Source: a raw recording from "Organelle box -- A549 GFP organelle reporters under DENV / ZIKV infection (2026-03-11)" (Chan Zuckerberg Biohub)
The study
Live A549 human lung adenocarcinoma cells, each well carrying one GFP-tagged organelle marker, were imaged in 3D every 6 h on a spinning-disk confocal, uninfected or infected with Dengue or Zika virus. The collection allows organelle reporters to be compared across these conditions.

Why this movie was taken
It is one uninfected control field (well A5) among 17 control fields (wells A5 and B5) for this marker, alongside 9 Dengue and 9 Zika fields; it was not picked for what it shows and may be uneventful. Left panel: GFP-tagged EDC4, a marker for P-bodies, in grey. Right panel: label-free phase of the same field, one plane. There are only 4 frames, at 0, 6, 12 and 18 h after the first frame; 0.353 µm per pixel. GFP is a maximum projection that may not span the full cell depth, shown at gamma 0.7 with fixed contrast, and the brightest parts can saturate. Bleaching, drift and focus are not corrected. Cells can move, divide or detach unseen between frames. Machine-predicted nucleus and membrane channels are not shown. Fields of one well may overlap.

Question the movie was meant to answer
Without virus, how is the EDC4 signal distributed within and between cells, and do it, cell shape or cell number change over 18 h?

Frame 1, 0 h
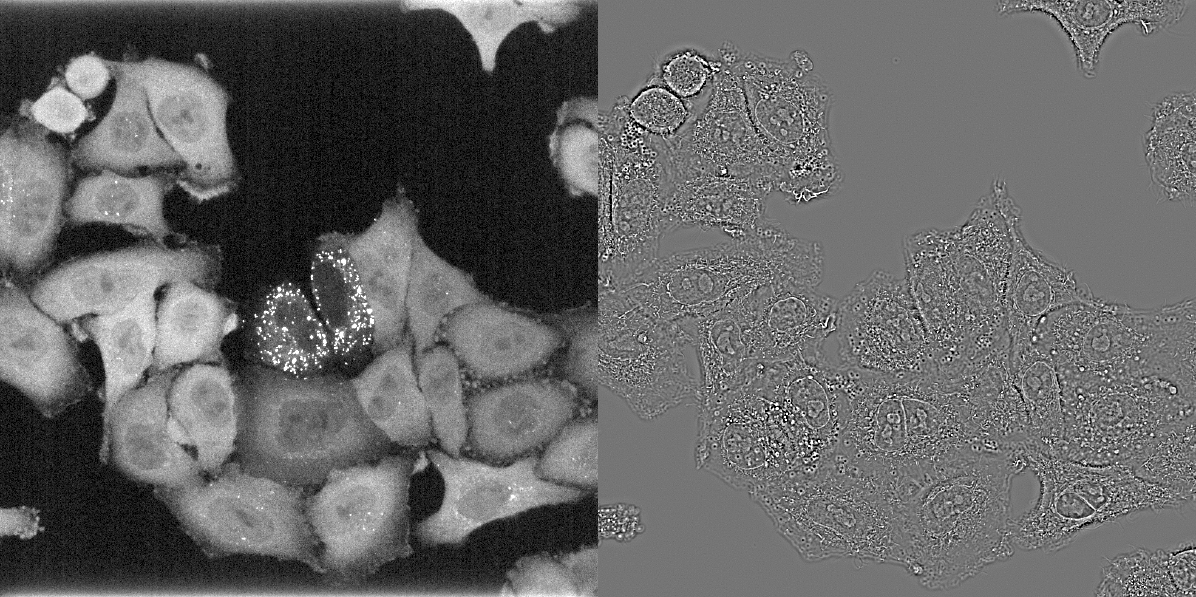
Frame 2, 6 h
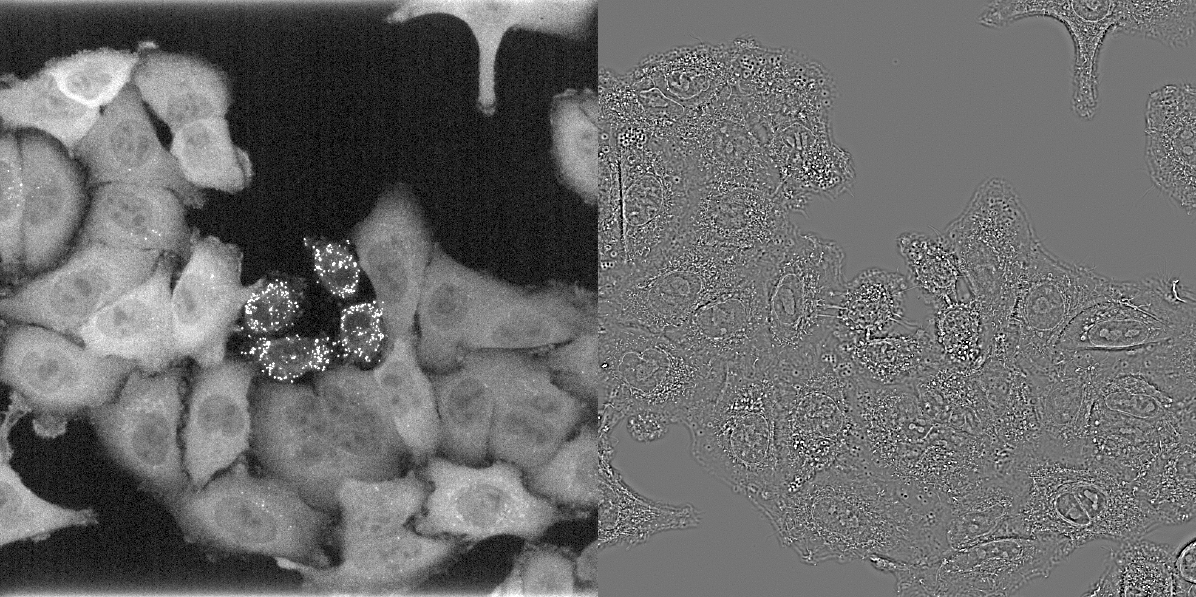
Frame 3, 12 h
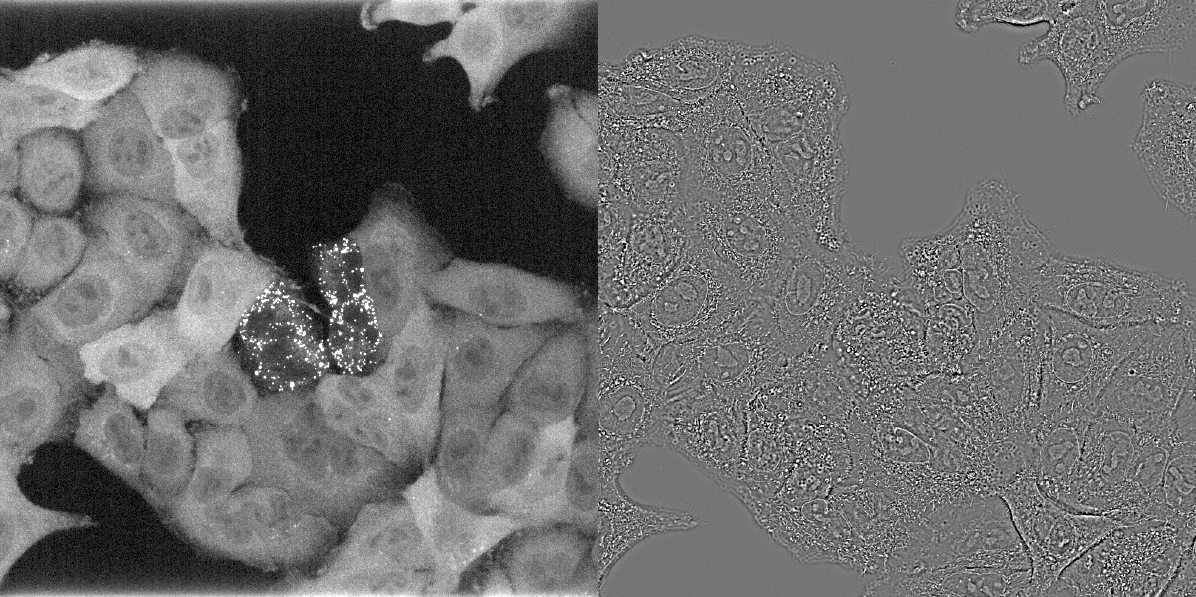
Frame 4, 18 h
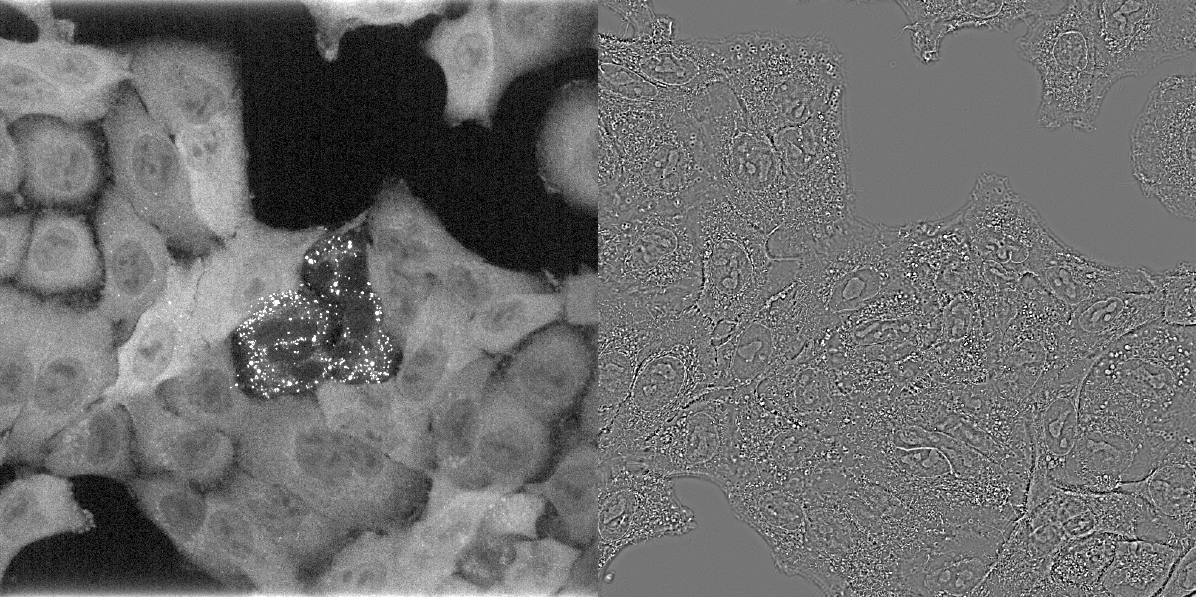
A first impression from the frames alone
The condensed EDC4 state persists through probable division and stays sharply confined to one group. Two punctate cells at 0 h are replaced by four smaller punctate cells at 6 h, and the group remains punctate to 18 h while directly touching diffuse cells never gain comparable puncta. A stress-type response would be expected to fade or appear in neighbours, so an inherited, cell-intrinsic state is more likely. The earlier notes report similar isolated groups in two of three other control fields. A distinct reporter integration is the plain explanation; an epigenetic state of P-body assembly is the more novel one.

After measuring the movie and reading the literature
Spotty P-body reporter cells stay spotty after division
In one uninfected field, two cells with the P-body marker in many bright spots are replaced by four equally spotty cells joined in pairs, as after division, while the touching cells stay smooth; the likely but untested reason is that the labelled culture mixes cells whose tag behaves differently.

EDC4 is a scaffold of P-bodies, cytoplasmic granules of repressed mRNA. What cannot be tested here comes first: no frames exist between 0 and 6 h, no other P-body protein is stained, and the reporter line's construction is not recorded. Division, granule identity and cause are inferred.

The observation holds. In this uninfected A549 field most cells show diffuse GFP, while two touching cells carry many bright granules. At 6 h four smaller granular cells occupy the site, and the group is still granular at 18 h. Bright spots in the group number 101, 120, 120 and 122, against none in the surrounding ring in 4 of 4 frames. Touching cells differ within one frame, so focus, bleaching and scaling are not the cause; projection affects counts and nuclear haze but would not sort neighbours consistently.

At 6 h the phase panel shows a bridge in 2 of 2 cell pairs, supporting two divisions with 4 of 4 daughters granular. This is one event in one field. P-bodies normally dissolve in mitosis and reform with no memory of number (PMC3534667), so if these are P-bodies, something other than the granules probably persists.

Small persistent groups occur in 4 of 5 other movies: 2 of 3 controls, one Zika field and one Dengue field. None shows a clear doubling. Virus is not required.

Haze between granules is lower in the group than in distant cells in 19 of 19 frames with a detected group. In the main movie, mean GFP including granules is 279-310 against 352-383, a lower bound because of saturation. Higher expression is therefore a poor explanation. A mixed reporter population is the simplest fit, at about 65%: knock-in pools suffer random integration and tagged clones vary. A heritable cell state with an identical reporter would look similar.

Several measurements limit this. Two Dengue-field cells have both diffuse GFP and granules. That field's group loses spots, 141 to 47, partly because neighbours cover it. The ring holds up to 9 weak spots in other movies, and the Zika group drops below the detection limit at 18 h. Weak spots outside the main group fall from 98 to 16. The nucleus-to-cytosol ratio did not separate the classes. The classes are therefore not perfectly discrete.

No report of this pattern was found. Sorting granular and diffuse cells, genotyping the tag and staining endogenous EDC4 and DDX6 would decide it. Until then, EDC4 granule counts in the opened fields may depend on how many of these rare cells each field contains.

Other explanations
1. Heritable cell state of granule assembly, or a genetic subclone of A549, with an identical reporter: about 0.17. For: persistence through one probable division; intermediate cells; redistribution with similar total GFP would look like this. Against: strong diffuse GFP including the nuclear area in the majority is odd for a P-body scaffold, although projection may exaggerate it. No test here separates it from the best explanation.
2. Higher reporter expression driving condensation: about 0.05. Against: mean GFP not above other cells; saturation makes this a lower bound.
3. Transient stress or local signalling: about 0.05. Against: 18 h persistence and cell-sharp boundary in the main movie. For: spot number falls in DENV_6, where covering is a confounder.
4. Spots are lysosomal, autofluorescent or aggregated tag rather than P-bodies: about 0.05 alone, and compatible with the best explanation. One channel cannot decide.
5. Extra cells migrated in: about 0.03. Against: 2 of 2 paired bridges, smaller cells, same site, no second bright group in the field at 0 h.

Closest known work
Nearest: PMC3534667 (opened in part). Live U2OS GFP-Dcp1a and antibodies including Hedls (EDC4). Same: P-bodies followed across division; they dissolve in mitosis and reform in daughters. Differs: few bodies per cell (about 4 in G1, 7 in S/G2), no memory of number, and no rare strongly punctate class shared by sisters. Left as new: only one example of such a class persisting through a probable division, with four further persistent groups without a clear doubling.
- PMC12346671 (opened in part): random integration gives false-positive cells in knock-in pools. Same kind of cause; different gene, no P-bodies.
- PMC11037917 (opened in part): split-mNeonGreen-tagged clones have diverse genotypes and need screening. Not EDC4.
- PMC9987799 (opened in part): EDC4 regions needed for P-body interactions. No inheritance.
- PMC6795456 (not opened; abstract only): stable integrant-specific expression in polyclonal HIV reporter cells. Different system.

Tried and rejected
- Spot density per group area not used: the mask threshold partly fixes it.
- The first foreground mask covered nearly the whole frame, so ring means there include empty space; a stricter cell mask was run instead and replaces those means.
- Nucleus-to-cytosol ratio rejected as evidence: it did not separate the classes and sampling rings cross cells.
- Strict bimodality not claimed: intermediate cells and tiles exist.
- A second doubling was looked for in uninfected2_3; about two nuclei at 0 h and about three at 18 h by eye, no bridge seen, not counted as division.
- Not counted: total cells per field, the other control and virus fields not opened.

